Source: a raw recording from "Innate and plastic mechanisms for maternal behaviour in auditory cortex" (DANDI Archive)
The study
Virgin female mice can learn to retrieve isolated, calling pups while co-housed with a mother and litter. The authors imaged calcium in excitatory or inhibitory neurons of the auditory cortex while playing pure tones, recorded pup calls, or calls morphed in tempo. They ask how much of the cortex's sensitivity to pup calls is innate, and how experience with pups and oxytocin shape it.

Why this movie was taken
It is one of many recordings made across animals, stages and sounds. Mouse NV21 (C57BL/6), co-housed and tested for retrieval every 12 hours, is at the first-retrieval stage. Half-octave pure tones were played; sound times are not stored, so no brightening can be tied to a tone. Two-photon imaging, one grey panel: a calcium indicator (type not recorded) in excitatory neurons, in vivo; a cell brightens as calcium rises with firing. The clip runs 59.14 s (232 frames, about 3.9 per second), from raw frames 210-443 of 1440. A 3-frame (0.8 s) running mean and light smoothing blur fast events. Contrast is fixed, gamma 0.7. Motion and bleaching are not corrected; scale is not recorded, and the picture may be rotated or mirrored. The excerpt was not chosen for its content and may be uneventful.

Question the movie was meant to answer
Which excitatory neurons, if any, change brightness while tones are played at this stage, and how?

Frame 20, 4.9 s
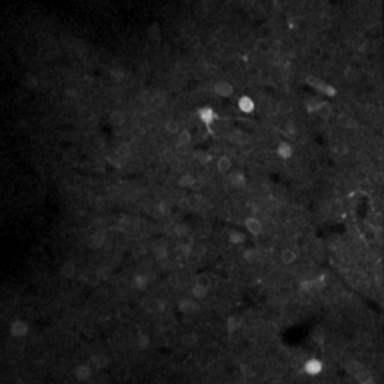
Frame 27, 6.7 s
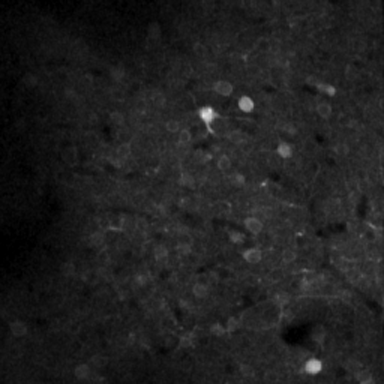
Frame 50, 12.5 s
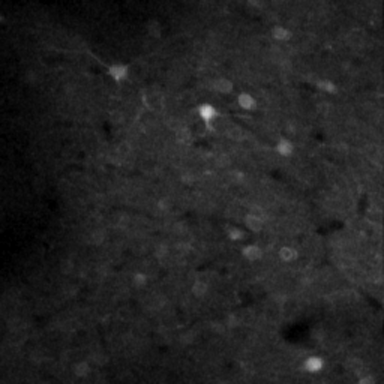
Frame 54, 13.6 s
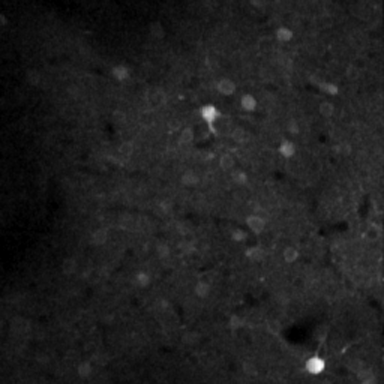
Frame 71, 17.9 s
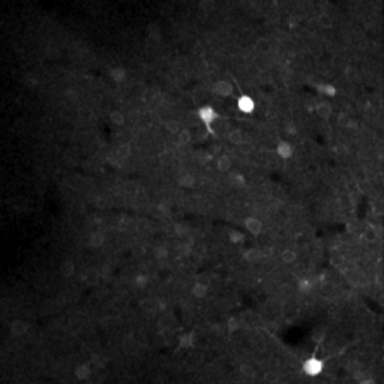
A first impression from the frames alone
The shared-event rhythm is 20 imaging frames, which divides the 1440-frame recording into exactly 72 steps. Notes: shared events fit a 5.12 s spacing, with peaks near frames 11, 31, 51, 131, 151, 191 and 211 of this clip. At about 0.256 s per frame, 5.12 s is 20 frames. The clip starts at raw frame 210, so the peaks lie close to raw frames 220, 240, 260, 340, 360, 400 and 420. Inference: trials may be tied to the frame clock, and 72 steps would fit nine tones played eight times. This could recover the missing sound times from phase alone. Caveats: 1440 has many divisors, the period was found after looking, and two other tone recordings reportedly do not share it. A frame-locked rhythm could also come from acquisition or motion.

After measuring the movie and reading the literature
Hidden tone schedule partly recovered from cell activity
In one minute of a mouse auditory cortex recording with no stored sound times, a minority of active cells brighten on a 20-frame beat, and the cells lit on three beats light again nine beats later, as expected if nine tones were cycled in a fixed order.

First, what could not be tested. Sound times are absent, only 232 of 1440 frames were available, and none of five other movies repeats the pattern. The claim therefore concerns one minute of one recording.

Within it, the shared brightening does keep time with the frames. The strongest rhythm is 20.0 frames, and the seven largest events fall within about two frames of raw multiples of 20. Smaller events do not: all 17 peaks together show no lock. Of 28 spots with at least three onsets, 8 sit mostly in a four-frame window at the boundary and 11 in the best window; windows at the opposite phase hold none. Other cells fire in shared bursts with no fixed phase, one of which contaminates the reader's peak at frame 31. So driven and spontaneous activity are mixed, and phase alone cannot label every event.

A stronger test is which cells fire. If nine tones cycle in a fixed order, patterns should return after 180 frames. Across all lags, recurrence is highest at 180. The three beat pairs nine apart correlate at 0.54, 0.42 and 0.43. One cell gives 1.81, 1.49 and 0.23 on the first three beats and 1.82, 2.07 and 0.07 on the tenth to twelfth. Shuffling block order while keeping the beat gives p 0.004, or 0.033 if any multiple of 20 is allowed; the preferred beat matches in 14 of 23 cells, against 3-10 for wrong pairings. Against this, one pair is weak across cells (0.15), and the effect loses first rank without its five strongest spots. Three beats were nearly silent, each silent step seen once.

Could processing produce it? The 3-frame mean blurs onsets by about a frame but cannot create a 20- or 180-frame period; fixed contrast and enlargement cannot either. The lumen and registration shifts lack the rhythm. The dark tissue margin has it, probably as out-of-focus neuropil. The excerpt matters most: it limits the test to 1.2 cycles, so eight repeats remain arithmetic.

A frame trigger is inferred. Twenty frames is 5.12 s at the recorded rate; a 5.00 s clock would give 175.8 frames per cycle, unless the true rate is 4 Hz.

The record gives no schedule and the paper could not be opened. The nearest work opened, PMC7728401, separates evoked from spontaneous activity with known stimulus times. What remains new is lost metadata, useful to anyone reusing the file.

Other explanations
(1) Acquisition or laser artefact, about 2%. It would not select different cells on different beats, and the vessel lumen lacks the rhythm (power 1.9). Against me: the dark tissue margin has it (power 24-28), formally one of the reader's refutation signs; I infer out-of-focus neuropil, since the margin is tissue.
(2) Motion, about 2%: registration shifts have power 0.3 and 2.1 at 20 frames. Joined 20-frame blocks: no jump at the boundary, but a static gap would not show; this would leave the beat as tone-evoked.
(3) Spontaneous shared bursts periodic by chance, about 5%. Such bursts exist, at frames 27, 101, 118, 177, 225, without phase.
(4) Tones in pseudo-random order with chance matches, about 20%. Block-order shuffle p 0.004 (0.033 for any multiple of 20) speaks against, on three pairs only.
(5) A separate 5.00 s sound clock: nine intervals would be 175.8 frames, against 180.1 measured. A true rate of 4 Hz would make 20 frames 5.0 s, so a frame trigger is unproven.

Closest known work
Nearest opened: PMC7728401 (passages read), which separates evoked from spontaneous calcium activity when stimulus times are known; the same mixture of driven and spontaneous cells, but here the times are inferred from the images. What is left as new is only the inferred schedule of this one public recording. PMC8387235 (passages read): same field; pure tones in pseudo-random sequence at 0.5-1 Hz for electrode mapping, so different timing, order and method. PMC12685297 (abstract only): repeated sounds recruit varying ensembles in auditory cortex, like the imperfect repeats here. PMC7677212 (source study): could not be opened.

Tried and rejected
Locking of all peaks without a size cut: none. The idea that the other tone recordings share the schedule: not supported. Motion and boundary-jump explanations: not supported. Comb search: 20 frames was best in the main movie only. Cell-drop test: lag 180 loses first rank once five top contributors are removed, expected in part because they are chosen for recurring. Literature searches found no protocol stating this interval and order.

